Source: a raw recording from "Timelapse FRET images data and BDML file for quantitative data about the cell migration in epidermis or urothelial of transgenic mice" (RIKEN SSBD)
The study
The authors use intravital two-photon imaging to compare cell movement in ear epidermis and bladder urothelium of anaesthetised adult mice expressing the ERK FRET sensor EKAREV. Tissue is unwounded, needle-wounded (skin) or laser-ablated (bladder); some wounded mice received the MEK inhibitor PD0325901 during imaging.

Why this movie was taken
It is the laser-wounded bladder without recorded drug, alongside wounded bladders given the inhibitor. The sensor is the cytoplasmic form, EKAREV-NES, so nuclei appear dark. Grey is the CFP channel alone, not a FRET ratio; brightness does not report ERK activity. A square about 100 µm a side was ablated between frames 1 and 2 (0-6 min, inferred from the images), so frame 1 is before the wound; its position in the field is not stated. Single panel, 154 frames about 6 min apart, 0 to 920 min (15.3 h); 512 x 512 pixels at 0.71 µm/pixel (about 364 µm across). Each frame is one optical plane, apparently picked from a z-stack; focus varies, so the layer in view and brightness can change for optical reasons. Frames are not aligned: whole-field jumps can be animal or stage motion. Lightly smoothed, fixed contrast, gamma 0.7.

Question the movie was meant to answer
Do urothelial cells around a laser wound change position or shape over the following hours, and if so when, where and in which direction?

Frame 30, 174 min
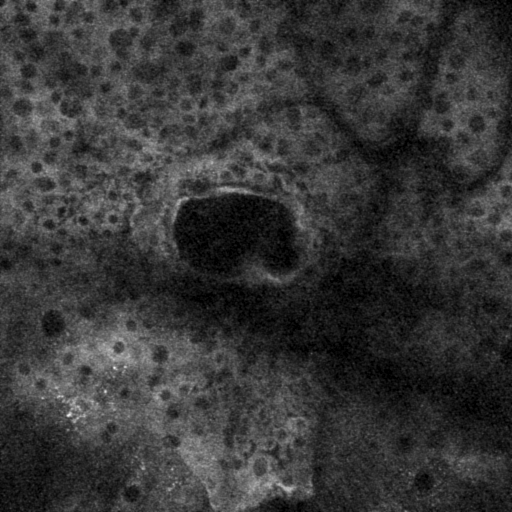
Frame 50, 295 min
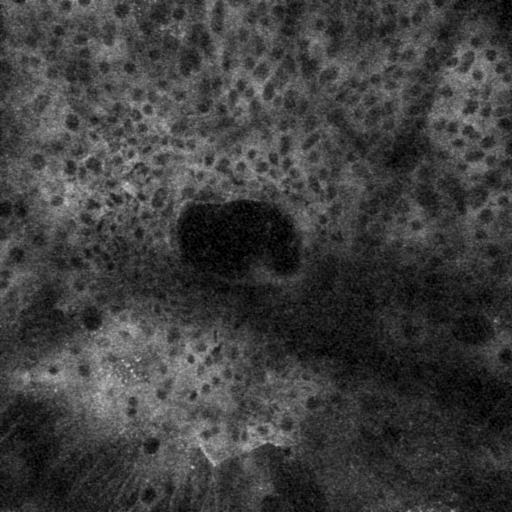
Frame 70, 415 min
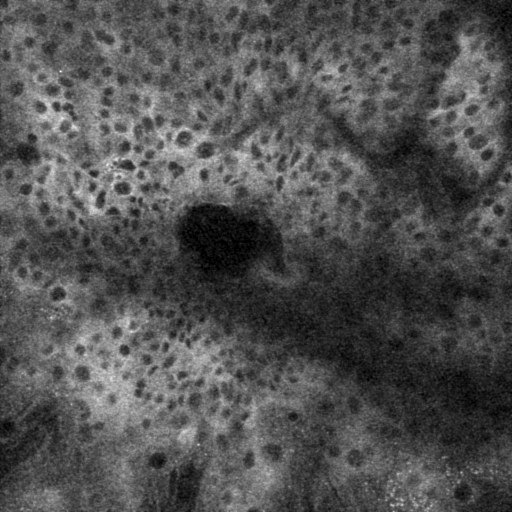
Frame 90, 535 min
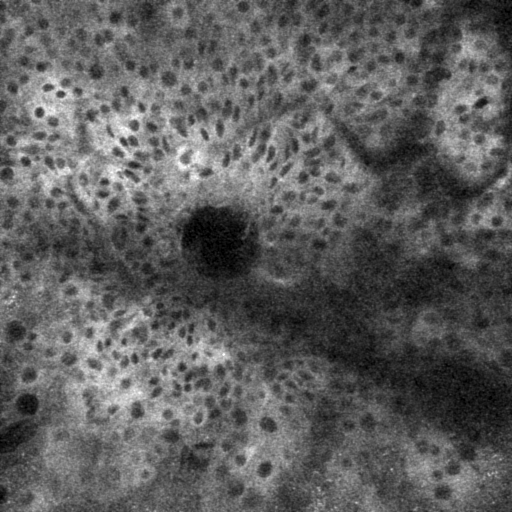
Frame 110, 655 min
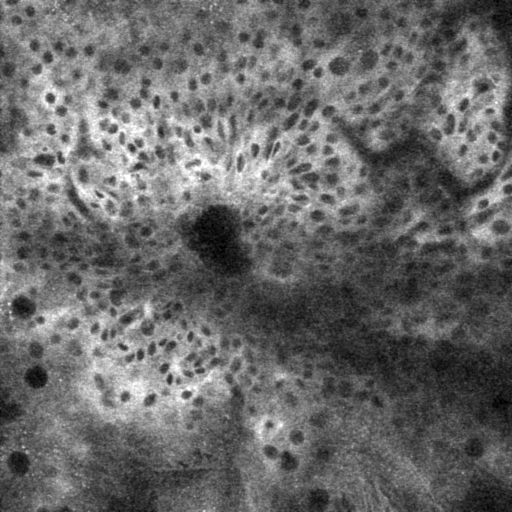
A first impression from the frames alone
Cells converge fastest while the gap stays the same size; the gap closes only as inflow fades. Seen: nuclei on all sides move inward from about 80-110 min and fastest at about 3-5 h, yet the gap stays near 87-90 by 57-65 µm until about 300-320 min, then shrinks while inflow falls to a few µm/h. Known from other epithelia: sheet advance and edge advance are usually coupled. Inference: arriving cells first fill the killed zone outside the rim and crowd or stack there, and the probably heat-coagulated rim resists until it yields or is shed. Changing depth is an alternative, because margin and sheet may be viewed in different layers.

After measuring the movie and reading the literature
Bladder lining flows in before its wound shrinks
In one live mouse bladder, lining cells slid toward a laser wound fastest at about 3-4 hours, but in the plane shown the hole barely shrank until about 5 hours; why it lagged is not settled, though part of its bright rim stayed fixed while the hole's edge withdrew past it.

The deciding tests, gap size at every depth and tissue thickness, cannot be run: each frame is one plane picked from a stack. That selection could itself make a closing wound look static or hide crowding. Display gamma and light smoothing could not create the motion; sector averaging removes drift but hides side-to-side differences.

Within that limit the timing is confirmed in the one undrugged wound. Lining cells converged fastest at about 3-4 h, moving 10-13 um/h at 75-105 um from the centre, and inflow faded to near zero by 11 h (tracker checked on imposed contractions). The hole lost about a fifth of its area between 0.5 and 5 h, then roughly halved between 5 and 8 h. Its shrinkage was about 6% of the area entering a 90 um circle, with windows from -2 to 12%. Beside the rim flow was slower, and the share would be nearer 20%.

The cells slide over a fixed base: a furrow moved at most about 7 pixels from frame 24 while flow paths near it covered 64-94. Bladder contraction is therefore unlikely.

The first reader's mechanism is only partly supported. The killed zone on the north and east was largely filled by about 90-110 min, before most of the inflow. In-plane nuclear density beside the rim did not rise to match. The SE arc of the rim stayed within a few pixels while the hole's right edge withdrew about 37 um, and nuclei appeared between them. But the north edge did move in by about 8 um during the fast phase, so the whole margin was not fixed. An anchored, burnt rim that cells later pass is my preferred cause, at about 50%; it is inferred, not shown.

Other wounds give no true replicate, since all three were drugged. Two of three lost dark area during inflow. The third is undecided: one segmentation shows a large fall, the other almost none. One of the three contained a bright-rimmed bleb, which kept its size for 6 h.

The likely source paper could not be opened; a review of it reports urothelial migration at about 10 um/h. In scratched skin, cells move toward the wound at once but enter only after jamming. The lag is thus a new case of a known kind, with an area budget and a partly fixed rim as the additions.

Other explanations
1. Layer mismatch (about 30%): the crater is seen in one plane while closure happens at another depth. Single selected planes could by themselves produce a flat gap and flat density. Against, only indirectly: fixed arc, gradual one-sided coverage. Needs z-stacks, which are not available here.
2. Jamming or pause before edge cells enter, without a special role for the rim (about 15%, may coexist). For: described in scratched skin; 20161129 may show some lag. Against: two wounds here close during inflow.
3. Wall contraction, emptying or motion (<5%): the near-linear velocity field fits, but the furrow and arc are fixed.
4. Filling of the killed annulus (first reader): seen by eye on the north and east, largely complete by 90-110 min, before most inflow; the dark south side cannot be judged and annulus area was not measured.
5. Rim yielding or shedding (first reader): came out against at the SE arc, which persists in place. Not excluded at the north edge, which moved inward.

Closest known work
PMC7723264 (passages opened), nearest: mouse skin scratch wounds. Same: basal cells move toward the wound at once without entering the bed, enter after a period of jamming, and bypass fixed obstacles. Differs: skin, longer times, near-edge cells faster than distant ones, no laser rim. Left as new: the same kind of lag in one bladder wound, an area budget, and a partly fixed rim.
PMC6387119 (opened): review of the likely source; same tissue, wound type and ~10 um/h; no lag or gap size in the passage read.
PMC13404738 (passages opened): inward compressive flow in cultured gaps; there flow accompanies closure and is driven by growth.
PMC5112504 (abstract only): intravital urothelium ERK method; no wound in the abstract.

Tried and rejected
Two gap segmentations in the main movie (threshold; radial path) leaked or missed the right lobe and were replaced by a watershed, which still leaks south in some frames. The first PIV summary crashed and was redone. Clipped areas in the other movies were redone; for 20161129 the two versions disagree and it is left undecided; late areas in 20161114 and 20161116 leak and are not used. In-plane crowding beside the rim was not found, although blob counts depend on depth and were not validated by hand. Whole-tissue contraction was tested and rejected. Not run because the data are single planes: gap by depth, layer counts, thickness.

